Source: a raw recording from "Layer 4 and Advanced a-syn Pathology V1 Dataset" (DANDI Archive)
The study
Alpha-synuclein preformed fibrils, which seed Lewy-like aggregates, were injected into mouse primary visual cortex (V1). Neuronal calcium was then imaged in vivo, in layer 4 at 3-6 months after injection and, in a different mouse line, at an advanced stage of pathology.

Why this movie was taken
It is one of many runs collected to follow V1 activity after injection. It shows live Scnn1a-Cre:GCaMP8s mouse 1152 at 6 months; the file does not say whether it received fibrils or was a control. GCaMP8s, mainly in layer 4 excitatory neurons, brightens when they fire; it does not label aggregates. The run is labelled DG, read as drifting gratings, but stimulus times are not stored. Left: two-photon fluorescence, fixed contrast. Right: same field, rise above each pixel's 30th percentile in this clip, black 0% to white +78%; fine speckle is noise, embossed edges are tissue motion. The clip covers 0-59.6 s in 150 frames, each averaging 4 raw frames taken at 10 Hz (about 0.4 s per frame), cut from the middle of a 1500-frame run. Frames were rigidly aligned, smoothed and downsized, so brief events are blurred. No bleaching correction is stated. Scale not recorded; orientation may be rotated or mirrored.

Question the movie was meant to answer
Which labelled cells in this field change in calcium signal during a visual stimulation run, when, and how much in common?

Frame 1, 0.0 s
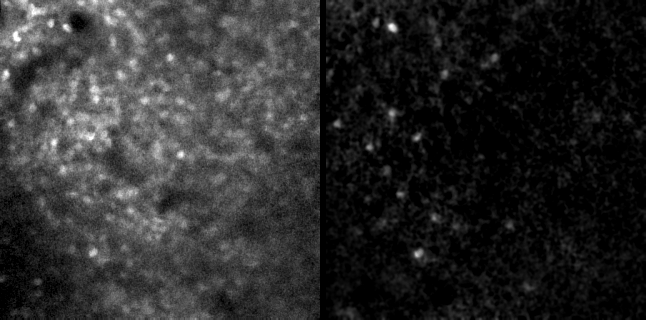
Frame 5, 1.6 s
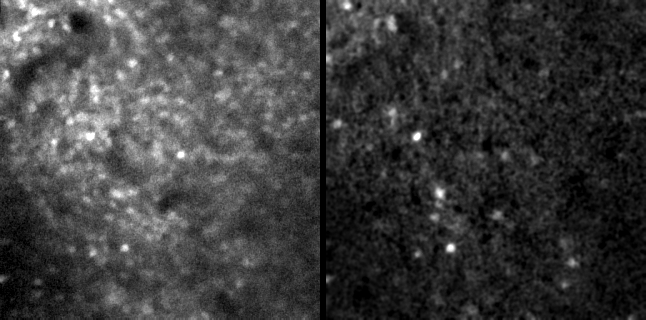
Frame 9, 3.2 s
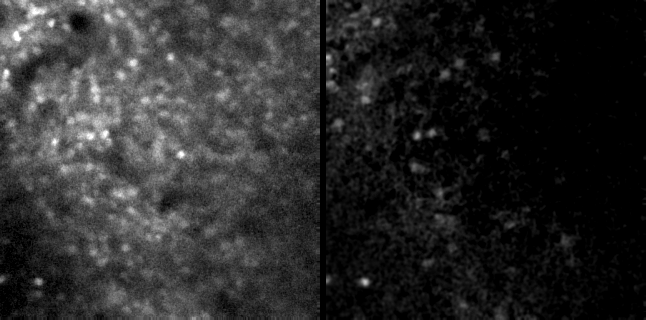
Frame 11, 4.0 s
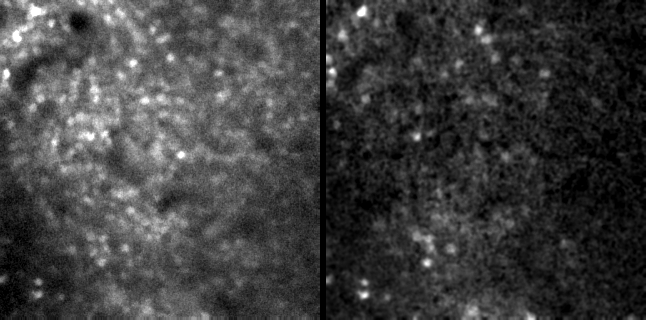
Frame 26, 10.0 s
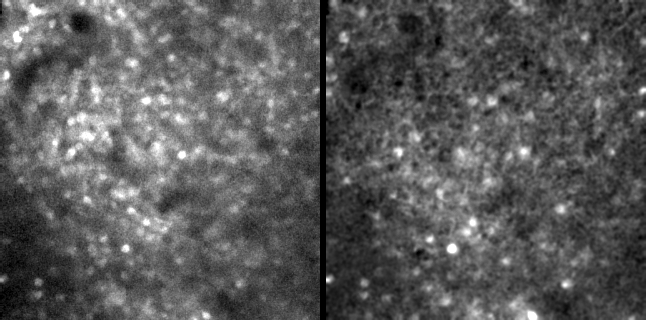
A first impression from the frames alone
The same groups appear in the same order twice, about 43-44 s apart. Seen in frames: at 0.0 s the gap cell and beyond-band cell stand out. At 1.6 s a dense-region cell, a band cell and a cell beyond the dense region lead. By 3.2-8.4 s the dense pair and dim-margin pair are up. The first two are active again at about 37.6-43 s, spots at the same places as the next three at 43.6-46.0 s, and both pairs at 47.6-48.0 s. The match is partial: the strong cells of 10-12 s do not return at 54-56 s. Inference: a repeated stimulus order or a recurring intrinsic sequence could explain this. The main rival is a recurring tissue position, because the tissue around the dark gap and field corner also brightens or embosses in both epochs and the resting pattern in the dense region looks alike in both.

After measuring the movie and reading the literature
Some visual cells return together, order unproven
In a one-minute recording of mouse visual cortex, eight picked cells are active near the start and again around 40-48 s, possibly because a visual stimulus or an alert state recurred, but the wider claim that whole groups return in the same order did not pass the tests.

The tests that would settle this cannot be run here: stimulus times, behaviour and a focus reference are missing, and one minute holds only one possible repeat. The order test that could be run came out against the claim.

The cells do come back. All 8 named cells are active in both epochs, by about 0.3-0.9 dF/F against noise near 0.05. Six of the 8 rise again 42-45 s later; the other two were already bright at the first frame, and their falls are 39-41 s apart. But several also fire in between, conspicuous cells of 4-9 s never return, and a very bright cell at 47.6 s was silent before.

The order does not hold beyond these picks. Of 250 regions, 31 start in both windows (16 expected), with weakly similar order (rho 0.36, p 0.048) and a median lag of 40.8 s; unrelated windows give order correlations as large of either sign. The best matching strip, at 39.6 s, is not significant once co-active cells are shifted together (p 0.12-0.33). None of the 5 other movies shows an ordered repeat.

Tissue returning to one focal plane is unlikely but was not measured directly. Regional shifts in the two epochs are at most 0.2 px, differences are isolated cell-sized spots, and close neighbours are uncorrelated. Against this, corner texture does recur and removing texture removes the match, though texture mostly reflects activity.

What does stand out is a 4.0-s rhythm in the mean signal in 3 of 5 grating movies and not in the spontaneous one. It scales with brightness, unlike an additive light leak. Cut into such cycles, this clip's best match is 0 s with 44 s (r 0.42; p 0.013-0.053), and the next two cycles do not match. Three of the 4 other grating movies have a comparable single match at other lags; one does not, nor does the spontaneous movie. Only 5 of 141 cells rise in both cycles here, and individual onsets are not locked to 4 s. I infer, without proof, a recurring stimulus condition; shared arousal is nearly as likely.

Processing: averaging 4 raw frames blurs onsets to 0.4 s but cannot create a 40-raw-frame rhythm or repeated cells. Rigid alignment leaves sub-pixel jitter. The right panel's baseline is within-clip, so I used the left panel. The 60-s excerpt does limit the claim: it cuts off the first two onsets and allows one repeat.

Nearest opened paper: recurring V1 ensembles (PMC8376248). Minute-scale sequences were sought in visual cortex and not found (PMC10781645). Injection status is unknown, so no link to fibrils can be made.

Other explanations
1. Shared arousal or running epochs (0-11 and 43-48 s) recruiting the same excitable cells, apparent order coming from picking examples: about 37%; can coexist with the above. For: brighter field in both epochs, overlap without reliable order, few cells in the matching cycle. Against: the single-cycle match exceeds group shifts, marginally (p 0.013-0.053). No behaviour recorded.
2. Fixed stimulus order or intrinsic ordered sequence: about 5%. For: 6 of 8 picked cells have lag 42-45 s; forward strip exceeds reverse (0.09 v -0.15; group p 0.015-0.04), but two other movies, one spontaneous, pass the same test. Against: group-shift p 0.12-0.33; consecutive cycles do not match; population lag nearer 40 s.
3. Recurring tissue position or focus (first reader's main rival) as cause of the cell events: about 7%. For: off-ROI texture, above all in the gap corner, resembles itself in both epochs; regressing 1-5 texture components removes the strip (0.09 to 0.01 to -0.16), beyond most time-shifted controls but within about 1-2 SD of them. The leading texture component is largely activity (r 0.92 with the leading cell component), so this test does not separate the two. Against: regional in-plane shifts in the two epochs <=0.2 px; gap contrast does not match (0.556-0.564 early, 0.578-0.580 late); changes are isolated cell-sized spots; neighbours within 20 px uncorrelated (r -0.05 to 0.03); activity-blind ROIs rise more than fall (34 v 7 at 47.2-48.8 s), although only 6 v 4 at 0-0.8 s. Focus was not measured directly.
4. Noise or repeated frames: about 1%. Cell peaks are about 9-20 times noise and the epochs only partly match.

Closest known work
Nearest: PMC8376248 (passages opened). Same: groups of V1 neurons recur in spontaneous and grating-evoked (2-s grating) activity. Different: layer 2/3, known stimulus times, many repeats, co-activity rather than a 44-s order. Left as new: only that a similar, weaker recurrence is seen in layer 4 here; no ordered sequence is established.
PMC10781645 (passages opened). Same: minute-scale cell sequences, tested in visual cortex. Different: wheel running in darkness; visual cortex had ultraslow periodic cells but no sequences, possibly following running speed, which favours the state rival.
PMC8643497 (passages opened). Same: fibril model with two-photon calcium imaging. Different: S1, striatal seeding, no sequences; injection unknown here.
PMC8397766 (abstract only). Same: repeated gratings give stable V1 responses. Different: across weeks.
PMC7318612 (abstract only). z-motion correction with an anatomical channel, which is absent here.

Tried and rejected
Regressing trend and global mean before the lag test: gave excess at 43-48 s in every movie including the spontaneous one, a regression artefact, discarded. Independent circular shifts: too liberal because cells co-fluctuate. Texture regression as focus test: confounded by activity and within 1-2 SD of shifted controls. Single-offset cycle test (group-shift p up to 0.0125 for the best pair, two consecutive p 0.0125-0.03): replaced by the test over all offsets and all movies, which is weaker. Sharpness: uninformative at printed precision. Matching the second 6-month run of mouse 1152: fields do not register.

